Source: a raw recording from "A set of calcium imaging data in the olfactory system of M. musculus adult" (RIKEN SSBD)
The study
In vivo two-photon GCaMP imaging of the adult mouse olfactory system (sensory neuron cell bodies, their axon terminals in olfactory bulb glomeruli, and mitral/tufted cells), comparing activity during nasal airflow and during odors at several dilutions.

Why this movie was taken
It is one of a series repeating the same field (posterior1) at airflow rates including 50, 100, 200 and 300 (probably mL/min); this is rate 50, trial 3. It shows olfactory sensory neuron axon terminals in glomeruli; the GCaMP variant and mouse line are not recorded. Both panels show the same 509 x 509 µm field (1.99 µm per pixel). Left: fluorescence in gray. Right: dF/F against the mean of 0-9 s; black no change, red to yellow to white increases (+12%, +32%, +60% or more), blue to cyan decreases (-10%, -20%). 104 frames, 0.429 s apart, 0.0 to 44.2 s. Stimulus times are not recorded; an onset near 13 s is inferred from other sampled trials, and the offset is unknown. Frames are a 3-frame running mean, with no motion or bleaching correction and no detector offset subtraction. Single sniffs cannot be resolved; fast flicker or banding may be aliasing.

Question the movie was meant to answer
Does fluorescence in the glomerular axon terminals change during airflow at this rate and, if so, where, when and in which direction?

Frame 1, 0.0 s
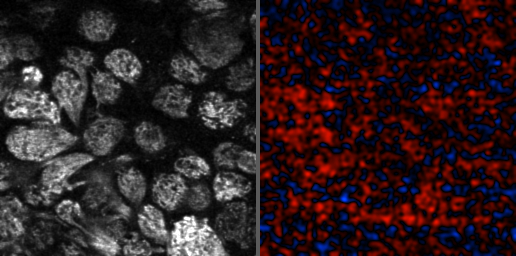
At rest, before the inferred airflow onset, the sensory axon terminals in this patch of olfactory bulb already show GCaMP fluorescence in a few dozen glomeruli. Each rounded or teardrop-shaped glomerulus is a fine meshwork of axon endings; the tapered ends and streaks of some are probably axon bundles entering from the nerve layer. The dark spaces between them probably hold unlabelled juxtaglomerular cells and blood vessels.

In mice generally, neurons expressing the same odorant receptor converge on one or a few glomeruli, so each glomerulus reports one receptor type. Action potentials open calcium channels in the terminals, GCaMP brightens, and glutamate release excites mitral and tufted cells, while local interneurons can inhibit that release. Many sensory neurons also respond to mechanical force, so airflow alone might recruit some glomeruli; this trial tests that at a low rate.

Resting brightness differs strongly between glomeruli, which could reflect indicator level, axon density, depth or basal calcium, so a bright glomerulus is not necessarily an active one. The dF/F map shows no clear glomerulus-shaped response: weak rises and falls mingle across terminals and gaps, and the slight positive bias toward one side is as likely to be noise, drift or early bleaching as spontaneous, breathing-driven activity.

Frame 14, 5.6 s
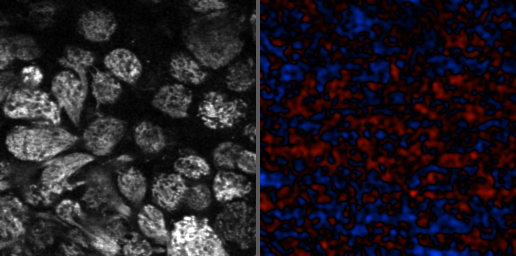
The sensory terminals remain near their resting calcium level, but that baseline drifts before the inferred airflow onset. Fluorescence runs slightly above the reference mean over the first two to three seconds, falls slightly below it across most of the field by about 4 s, and is mixed around zero again by 5.6 s, all within roughly ±10%. A few weak early rises match single glomeruli, including the small bright one and two near it, so some terminals may share low spontaneous or breathing-driven input. None persists, and the glomeruli keep their structure and relative brightness.

Most of the swing spans the dark gaps as well as the terminals, which argues against receptor-specific firing; brain movement, diffuse background or laser fluctuation could contribute, and the row-wise bands probably reflect changes during each scan. The partial recovery weakens early bleaching as the sole explanation. Any airflow response must exceed this wander and follow glomerular outlines.

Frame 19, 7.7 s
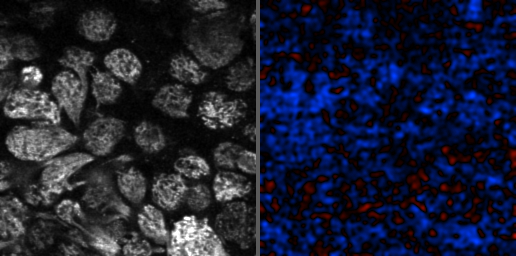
The sensory terminals still show no glomerulus-specific calcium signal. Instead, fluorescence slips into a second shallow, field-wide dip before the inferred airflow onset. The map is mixed at 5.6-6.0 s, then falls progressively, and by 7.7 s most of the field lies a few percent to about 10% below the reference mean, most evenly around the teardrop-shaped glomeruli and their neighbours. The gaps dim along with the terminals, and each glomerulus keeps its outline and axonal meshwork.

Lower spontaneous firing or presynaptic inhibition by local interneurons could reduce terminal calcium, but neither readily explains dimming in the gaps. A shared cause is more likely: slight axial brain movement, changing blood volume absorbing light, or laser drift. Because a similar dip came near 4 s and recovered, aliased breathing is possible, though two dips do not establish a rhythm. A brief rise at 6.0-6.4 s lies mostly in a dim gap and fades, so it is not evidence of a glomerular response.

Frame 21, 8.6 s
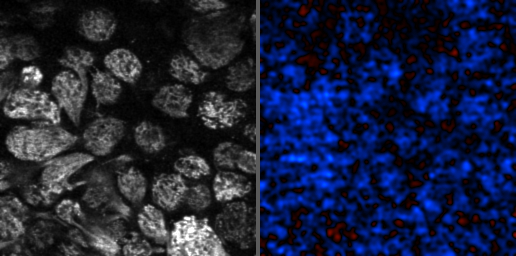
The sensory terminals remain at rest without a receptor-specific signal, while the field-wide dip before the inferred airflow onset deepens slightly and spreads. By 8.2 s it has reached the band of glomeruli and axon bundles that was still mixed at 7.7 s. By 8.6 s most of the field lies below the reference mean, down about 10% in places around the large tapered glomerulus and its neighbours. The dimming crosses from terminals into gaps, and no single glomerulus stands out in either direction.

A drop in spontaneous input across many receptor types could contribute, but the lack of glomerular boundaries still favours a shared cause such as slight axial movement, blood volume or laser drift. Because the dip persists rather than rebounding quickly, slow drift, including some bleaching, is again plausible alongside aliased breathing. The terminals would therefore enter airflow from a slightly lowered baseline, so a later return toward zero would not by itself show activation.

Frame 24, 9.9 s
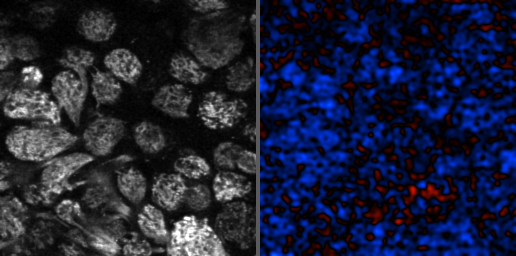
The sensory terminals produce the first locally concentrated rise since the early weak ones, while the field-wide dip begins to ease. From 9.4 s, a weak increase of roughly 10% gathers over the round, coarsely meshed glomerulus beside a dimmer neighbour, and it is still there at 9.9 s. Weaker patches appear near the axon bundle and the edge of a glomerulus close by. Around the large teardrop-shaped glomeruli, fluorescence stays below the reference, so the recovery is uneven.

One possibility is a brief spontaneous or breathing-driven burst raising calcium in one receptor-defined set of terminals. However, the rise fills the glomerulus unevenly and extends toward its border, so a small tissue shift or noise could also produce it. Its persistence is weak evidence, because the running mean makes neighbouring frames share data. It precedes the inferred airflow onset by about 3 s, so attributing it to airflow would be premature; if it strengthens within that glomerulus's outline, real terminal activity becomes more likely.

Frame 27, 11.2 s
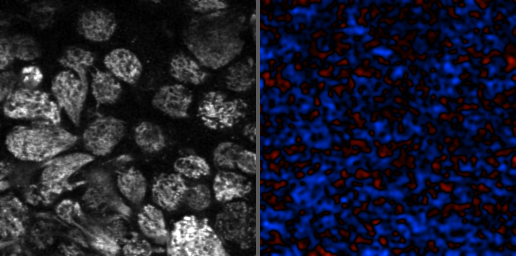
The sensory terminals settle back toward their resting baseline, and the one local candidate for activity does not develop. The rise over the coarsely meshed glomerulus and its dim neighbour breaks into fragments by 10.3 s and has no coherent patch left by 10.7 s. A brief spontaneous calcium transient could clear this fast, but a fluctuation in a single frame would also last about three frames under the running mean. Because the rise never filled a glomerulus, noise or slight movement is now the likelier reading.

Meanwhile the field-wide dip eases: by 11.2 s weak rises and falls mingle across terminals and gaps, with slight dimming lingering near the tapered end of the large teardrop-shaped glomerulus. This partial recovery, shared by terminals and gaps, weakens bleaching as the main cause and favours reversible movement, blood volume or laser fluctuation. No glomerulus is clearly active as the inferred airflow onset approaches.

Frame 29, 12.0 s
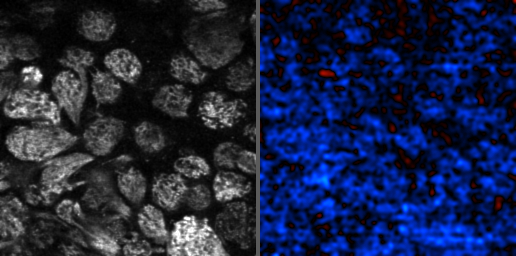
The sensory terminals enter a third shallow, field-wide dip rather than an airflow response. Mixed weak rises and falls at 11.2 s give way within two frames to dimming of a few percent to about 10% over most of the field. It is slightly deeper at the frayed lower edge of the streaked glomerulus and in a row-wise band across the brightest glomerulus and its dim neighbour, and weakest at the opposite end of the field. Gaps dim with terminals, so receptor-specific inhibition is still a poor explanation.

Dips near 4, 8.6 and now 12 s hint at a slow recurrence of about 4 s. Breathing slightly faster or slower than the frame rate could alias to this, and slow vessel-diameter changes are another candidate; three dips cannot separate them from irregular drift. A small rise where the upright teardrop glomerulus meets the smaller one above it lasts two frames but fills neither, so it is probably noise or an edge shift.

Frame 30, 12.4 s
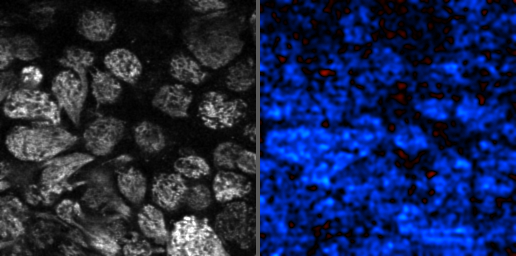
The sensory terminals sink further in the shared, field-wide dip, and no axon group yet departs from its neighbours. Between 12.0 and 12.4 s the loss deepens to about 10% or slightly more across the large horizontal teardrop glomerulus, the round one at its tapered end and the streaked one below, ending along parts of their borders. Patches also gather on a few other glomeruli, while weaker dimming persists in the gaps.

These outlines look receptor-specific but probably are not. The unsubtracted detector offset mutes dF/F in dark gaps; with the dark level discounted, terminals and gaps are both down roughly 10%, and glomeruli differ from one another no more than in the earlier dips. Less spontaneous firing or presynaptic inhibition in chosen axon groups is therefore a poor explanation. A common scaling of brightness, through axial focus, blood volume or laser power, fits better; sideways movement is too small, under about 0.2 µm. Three other trials at this rate show at most about a 3% dip at this moment, so it belongs to this run rather than to airflow. It lowers the baseline, so the terminals are best judged against quiet neighbours.

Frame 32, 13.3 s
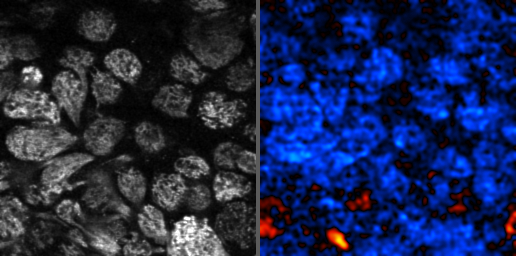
A subset of sensory axon terminals now starts to gain calcium, the first convincing receptor-selective activation in this trial. Nothing stands out at 12.9 s. By 13.3 s, separate rises occupy the glomerulus at the lower-left edge, part of the hazy glomerulus near the axon bundles, the small dim one beside a coarsely meshed neighbour, and the border of a dim glomerulus at the opposite edge. The strongest, about 30%, is a compact spot beside the streaked bundle. Neighbours remain below reference, so a field-wide gain change cannot explain this. In three other trials at this rate the same glomeruli rise at the same time to within a frame, so the activation is locked to the protocol rather than a chance breathing-driven burst. Airflow probably drives these neurons, mechanically or through trace odor.

All the rises lie in one end of the field, perhaps because onset fell partway through a raster scan. The averaging mutes and blurs their start.

Elsewhere, dimming of about 10% persists. Gaps and quiet terminals have lost about the same fraction once the detector's dark level is discounted, so it still reads as the shared dip rather than as reduced terminal calcium.

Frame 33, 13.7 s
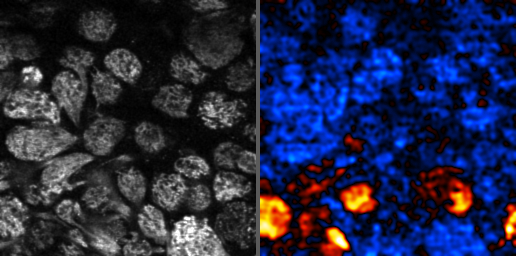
The recruited sensory axons load their terminals with calcium quickly, and the response now fills whole glomeruli. Between 13.3 and 13.7 s the lower-left edge glomerulus rises from a patchy 10-20% to about 30-60%. In the haze near the axon bundles, a compact round glomerulus rises by 30-45% and becomes distinct in the raw fluorescence, so a receptor-defined terminal group that was dim at rest has probably switched on. The small dim glomerulus and the one at the opposite edge strengthen too, largely along one side. These sharp outlines favour action-potential-driven calcium entry over movement, although the averaging spreads the climb across frames.

Weaker rises appear in the streaked glomerulus, which was dimming earlier, and at one edge of the round one by the large teardrop's tip. The far half of the field stays about 10% low, so partial-scan timing is now a weaker explanation for the clustering; these receptor groups may simply be more sensitive to airflow or trace odor.

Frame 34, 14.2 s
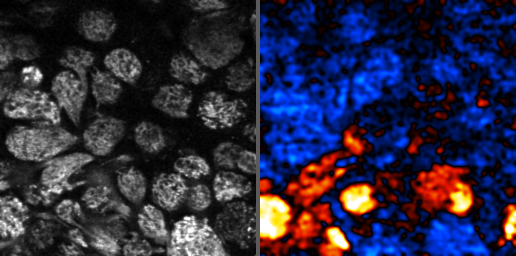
The active sensory axons keep loading calcium, and a second, weaker tier of terminals joins them. In the compact round glomerulus, the rise climbs from 30-45% to about 50-60% or more and now fills its outline; the lower-left edge glomerulus reaches a similar level. The map tops out at 60%, so both peaks may be larger. The coarsely meshed glomerulus beside the small dim one goes from scattered flecks to a 15-25% rise across its body, and the streaked glomerulus also fills in. The streaked glomerulus had been carried down by the shared dip, so its net gain is larger than its colour-coded value suggests.

The weaker group may carry receptors less sensitive to airflow or trace odor, but it could have started simultaneously and only now risen above noise. Differences in resting brightness also affect dF/F, so the ranking is not a direct ranking of firing.

The brightest glomerulus, close to responders, and much of the far half stay about 10% low, so recruitment remains selective. The rise at the edge of the round glomerulus by the teardrop's tip strengthens but still fills only part of it.

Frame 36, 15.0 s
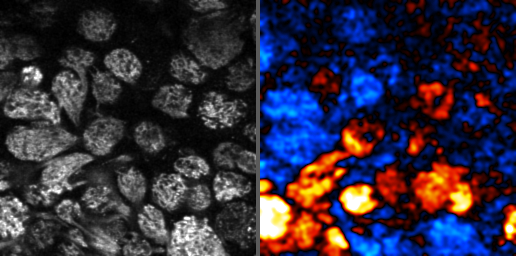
Recruitment of sensory axons widens, with terminals of more receptor groups gaining calcium as the first responders hold or climb. The rise in the round glomerulus by the large teardrop's tip spreads from one edge around most of its outline by 14.6 s, leaving a small unresponsive patch. Two more glomeruli join at about 10-25%: the small tapered one beside the compact responder, and one farther off, beyond the cluster of early responders. The upright teardrop's upper body rises weakly only by 15.0 s. These later groups may need more sniffs or a stronger stimulus, or their signals may simply take longer to exceed the noise and the lowered baseline.

As the gaps recover toward baseline, dimming of about 10% or more remains in the outlines of the small glomerulus beside the upright teardrop, the large horizontal teardrop, its coarse neighbour and the brightest glomerulus. A brighter glomerulus near the first dims much less, so resting brightness alone is a poor explanation. The small glomerulus moved with quiet neighbours through the shared dip and has fallen below them only since about 13.5 s. Selective reduction of its terminal calcium, through less firing or presynaptic inhibition, therefore begins alongside the activation, not before it.

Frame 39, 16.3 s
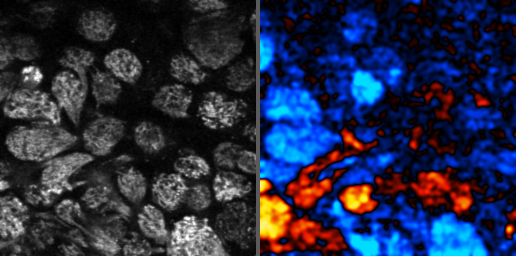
The sensory terminals pass their peak: calcium now falls in nearly every recruited glomerulus, steadily from 15.0 to 16.3 s. The compact round responder drops from 60% or more to about 35-45%, and the lower-left edge one also leaves its peak while staying strongly raised. Weaker members lose most of their signal: the upright teardrop's upper body and much of the small tapered glomerulus return near baseline, and the round one by the teardrop's tip keeps a rise only along the edge where it began. Calcium entry has probably fallen below clearance. In trials of this field at rates 200 and 300 the main responders stay raised until about 24 s, so if the timing is shared, airflow is probably still on. Receptor adaptation, presynaptic inhibition or a brief trace of odor at onset are then likelier causes than the end of airflow.

Dimming meanwhile deepens past 20%, where the map tops out, in much of the small glomerulus beside the upright teardrop, and to nearly 20% in the brightest one. These sharp outlines strengthen the case for reduced terminal calcium, through less firing or presynaptic inhibition. A shared loss of roughly 10% also lies under the whole field, but cannot account for either change.

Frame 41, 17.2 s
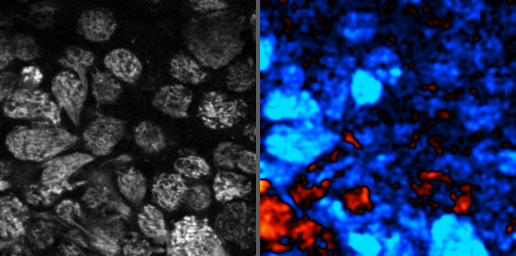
The recruited sensory axons lose terminal calcium rapidly, while the suppressed groups keep sinking. The compact round responder falls from about 35-45% to roughly 10-20% within 0.9 s, and the lower-left edge glomerulus to about 15-25%; the streaked and coarsely meshed glomeruli break into remnants. Calcium entry has probably dropped sharply, so extrusion and indicator unbinding now dominate, most likely through adaptation or presynaptic inhibition while airflow continues.

Dimming reaches at least 20%, the limit of the map, across much of the large horizontal teardrop and its coarse neighbour, joining the small glomerulus beside the upright teardrop, the brightest one and a patch along the axon bundle. With the detector's dark level discounted, the small glomerulus is down by about 35%, against roughly 10% in quiet terminals. Suppression is still deepening after excitation has peaked, which would suit slow presynaptic inhibition, or lower firing revealed gradually as basal calcium clears.

The narrow rise between the teardrop's tip and the round glomerulus persists as a strip. Tissue shift here is under about 0.2 µm, and the strip responds in every trial examined, more strongly at rate 300, so it is probably a bundle or compartment of strongly responding axons.

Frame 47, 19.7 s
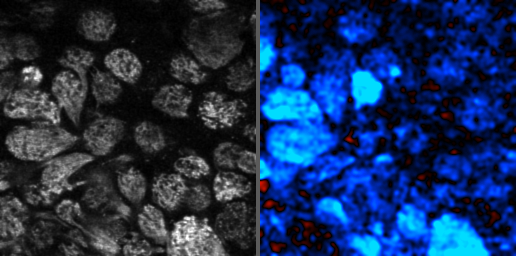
The excited sensory terminals finish clearing their calcium while suppression continues and still spreads. The compact round responder loses its last 10-20% by about 18.5 s and then sits slightly below reference. The lower-left edge glomerulus and the coarsely meshed one beside the small dim glomerulus clear more slowly, leaving fragments by 19.7 s. This stagger may reflect different amounts of residual firing or calcium load. At rates 200 and 300 the main responders are still raised at this time, so at this low rate the response has probably faded during continuing airflow.

Dimming stays at 20% or more in the small glomerulus beside the upright teardrop and near 20% in the brightest one. It deepens to roughly 15-20% within the oval glomerulus beside the brightest one, sharpens in the small bright glomerulus, and eases slightly in the large horizontal teardrop. These divergent courses are hard to explain by a shared drift. In other trials at this rate the same small glomerulus, brightest one and oval one dim too, so part of the suppression repeats with the protocol. GABA-B inhibition of these terminals is thought to be largely intraglomerular [PMC7335155], so lower sensory firing is the simpler cause where no excitation came first.

The strip at the teardrop's tip shrinks but outlasts most responders.

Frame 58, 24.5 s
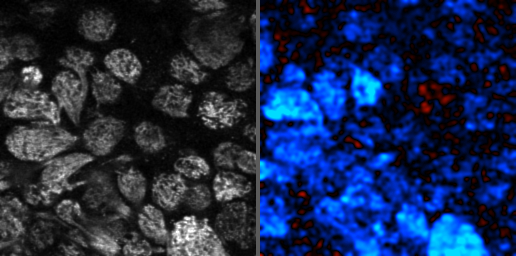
The suppressed sensory terminals begin to recover, each group at its own pace, while the earlier responders slip below baseline. The large horizontal teardrop eases first, from about 15-20% below reference to about 10% by 24.5 s. The axon-bundle patch fades over the same stretch, but the small glomerulus beside the upright teardrop starts to recover only from about 23 s. The brightest glomerulus and the teardrop's coarse neighbour remain lowest, and the upright teardrop dims slightly more. Reversible but unequal recovery argues against bleaching as the main cause and fits returning sensory firing or fading presynaptic inhibition. At rates 200 and 300 the sustained responses collapse from about 23.5-24 s, so airflow probably ends about now, if the timing is shared; the small glomerulus's recovery would then mark the offset.

The compact round responder and the lower-left edge glomerulus now sit roughly 10% low. The compact one also undershoots in other trials at this rate, so spontaneous firing may drop after strong activation.

A round glomerulus in the quieter far half shows a patchy rise of up to about 7% from 23.6 s, which is close to noise.

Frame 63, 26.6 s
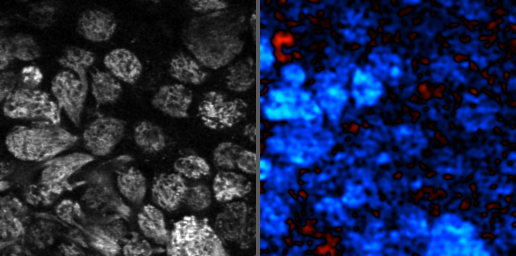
The suppressed sensory terminals keep recovering, now including the group that lagged: the brightest glomerulus eases from nearly 20% below reference to roughly 10%, mostly after 25.3 s, and the oval one beside it lightens too. The small glomerulus beside the upright teardrop also recovers partway, while the horizontal teardrop's coarse neighbour stays among the lowest. Such staggered recovery fits sensory firing returning or presynaptic inhibition fading at different rates.

The compact round responder stays about 10% low while the haze around it recovers, so its outline now stands out. That strengthens a true drop below baseline after activation, perhaps from reduced spontaneous firing.

A new rise of about 15-25% builds from 25.3 s over part of a dim glomerulus near the upper-left edge, while its neighbour remains low. The same glomerulus rises at about 24-26 s in three other trials at this rate and, more weakly, at rate 200, which makes a chance burst unlikely. It is probably a delayed response of one receptor group, released or driven near the end of airflow. The detector offset makes dF/F understate changes in a dim glomerulus like this. The far-half glomerulus's rise shrinks to fragments, so it was probably noise.

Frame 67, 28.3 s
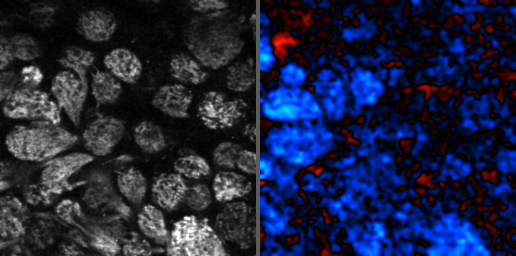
The suppressed sensory terminals keep recovering at unequal rates. The small glomerulus beside the upright teardrop eases from about 15-20% to roughly 10% below reference, and the upright teardrop lightens unevenly. The horizontal teardrop's coarse neighbour still holds dimming of 15-20% along its lower part, while the small bright glomerulus barely changes. The gaps return to mixed values around zero, so the shared dip is relaxing too, but the dimming left inside these outlines still points to lowered terminal calcium, through reduced sensory firing or lasting presynaptic inhibition.

The compact round responder's outline fades back into the haze around it, so its drop below baseline is probably also ending.

The patch near the upper-left edge persists at about 15-25% and changes shape without filling its glomerulus. Sideways movement there is under about 0.2 µm and the rise recurs in other trials, so sustained delayed activity in part of that glomerulus is a better reading than a tissue shift. Thin rises also form along the upper borders of the streaked glomerulus and of one in the far half. They are close to noise, though a similar line follows the streaked glomerulus in other trials.

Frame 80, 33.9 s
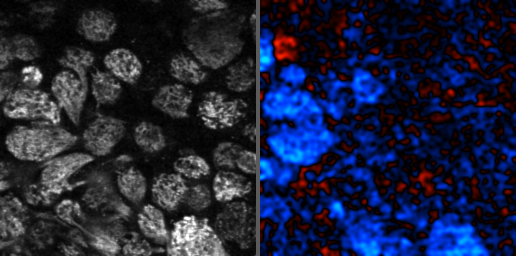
The sensory terminals slow their recovery and settle into a patchwork of lowered baselines. The upright teardrop comes back part of the way, to within 10% of reference, and the large horizontal teardrop's coarse neighbour eases from 15-20% low to roughly 10-15%. The horizontal teardrop, which recovered first, darkens in patches along its lower side at 32.2 s, but its average moves by only about 2%, no more than noise. The brightest glomerulus also barely changes, while the axon-bundle patch slips back a few percent. Firing has probably found a new, lower level in these groups, with a small shared loss beneath it.

The dim glomerulus near the upper-left edge holds its rise of about 15-25%, which by 30.9 s covers more of its outline. Its neighbour stays strongly dimmed, as it also does after airflow onset in other trials. With no measurable sideways shift between them, the pair more likely reflects two receptor groups with opposite responses, one delayed and raised, the other suppressed. Weak flecks in the lower streaked glomerulus persist without filling it, so they are not clear reactivation.

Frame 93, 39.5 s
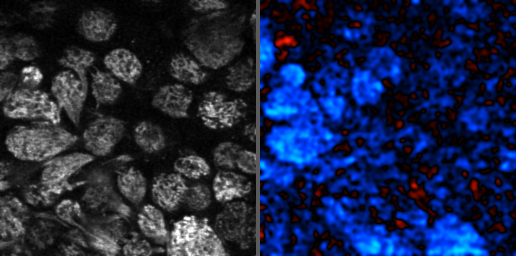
The sensory terminals show no new activation, and the suppressed groups hold a plateau rather than recovering further. The upright teardrop stays just under 10% low from 33.9 to 39.5 s, the small glomerulus beside it holds around 15% when the detector's dark level is discounted, and the small bright one stays slightly lower than that at moments without a clear trend. The horizontal teardrop, its coarse neighbour and the brightest glomerulus remain about 15% low in the same terms, so dimming has outlasted the excitation by about 20 s. Darker frames come and go within these outlines, but their averages move by only about 2-3%, too little to show renewed suppression.

Quiet glomeruli in the same field are themselves about 5% low, so a shared loss, from focus drift or bleaching, supplies part of the residue. The remainder could be lower sensory firing that has not returned, or slowly fading presynaptic inhibition.

The upper-left glomerulus's rise declines to a smaller patch by 39.5 s, as a waning delayed response would. A small spot at the border of a coarsely meshed glomerulus never fills it, so it is not evidence of reactivation.

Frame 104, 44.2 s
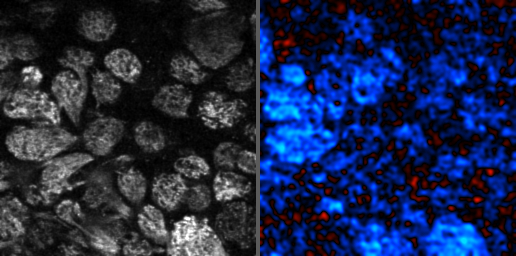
The sensory terminals end the trial without a second activation and without regaining their starting baseline. The small glomerulus beside the upright teardrop keeps about 15% of dimming within its outline from 40.3 to 43.3 s, continuing its plateau. The horizontal teardrop, its coarse neighbour, the small bright glomerulus and the brightest one also stay roughly 10-20% low, while many gaps mix around zero. Quiet glomeruli are 5-7% low, so focus drift or bleaching supplies a share. In three other trials at this rate the small glomerulus is back to within about 5% of baseline, or above it, by this time, so its full residue here is not a fixed feature of the response.

The upper-left glomerulus's rise fluctuates at roughly half its peak and is weak in the final frame. Crescents at two far-half glomerular borders are near noise; sideways movement is too small to explain them.

Overall, selected terminals gained calcium from about 13 to 17 s, near the inferred airflow onset. Others lost it from about 13.5 s, below a shared dip that began before onset, and recovered in part from about 23 s; one group rose late, from about 25 s.

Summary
Olfactory sensory neurons with the same receptor send their axons to shared glomeruli. Firing opens calcium channels in the terminals, GCaMP brightens, and transmitter is released, while local interneurons can inhibit release. From 0 to 12.9 s the terminals showed no sustained receptor-specific signal, only shallow field-wide swings shared with the gaps, ending in a shared dip of roughly 10%. From 13.3 s a few glomeruli gained calcium, and by 14.2-14.6 s the compact round responder and the lower-left edge glomerulus had risen to about 60% or more, where the map tops out. Weaker groups joined until 15.0 s. Calcium fell from 15.0 to 17.2 s and had mostly cleared by 19.7 s. Other glomeruli began to sink below quiet neighbours at about 13.5 s and passed 20% below reference by 16-17 s, probably through lower firing or presynaptic inhibition. They recovered unevenly, most from about 22-25 s, then held a plateau 10-20% low to 44.2 s. One dim glomerulus rose late, from about 25 s.

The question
Yes, with timing inferred. Fluorescence changes in both directions and in selected glomeruli. Increases appear at 13.3-15.0 s in a cluster toward one end of the field and largely end by 19.7 s. Decreases affect other glomeruli, including the brightest one, the small one beside the upright teardrop, and the horizontal teardrop with its coarse neighbour. They start with the increases, are clear at 16.3-24.5 s and persist in part to 44.2 s. Three other trials at this rate repeat the increases to within a frame or so, the main decreases and the late rise, so these follow the protocol. The dip before 13 s does not repeat and is shared by the gaps, so it is not an airflow effect. At rates 200 and 300 the main responders stay raised until about 24 s. Airflow therefore probably lasts about 10 s, and the low-rate response fades while it continues, if the timing is shared. Without recorded stimulus times or a no-airflow control, the link to airflow itself, rather than trace odor, remains inferred.

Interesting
1. At this rate excitation lasts about 3 s, although the same terminals can stay active for about 10 s at higher flow. Adaptation, presynaptic inhibition or a brief trace odor at onset could explain it. Confidence is high for the difference, low for mechanism. Test with recorded flow, filtered air and GABA-B blockade.

2. Suppression is selective, repeats across trials and begins to lift in some glomeruli near the probable end of airflow. Lower sensory firing is the simplest cause, because GABA-B inhibition of these terminals is thought to be largely intraglomerular [PMC7335155] and spontaneous firing gives terminals calcium to lose [PMC13116878]. Several dimming glomeruli were bright at rest and several strong responders dim, though the detector offset understates changes in dim ones. Confidence is moderate. Test with receptor-neuron recordings and a calcium-insensitive reference fluorophore.

3. The dim upper-left glomerulus rises only from about 25 s, beside a suppressed neighbour. It may be a response to the end of airflow or a rebound of one receptor group. Confidence is moderate for the event, low for its cause. Test by varying airflow duration.

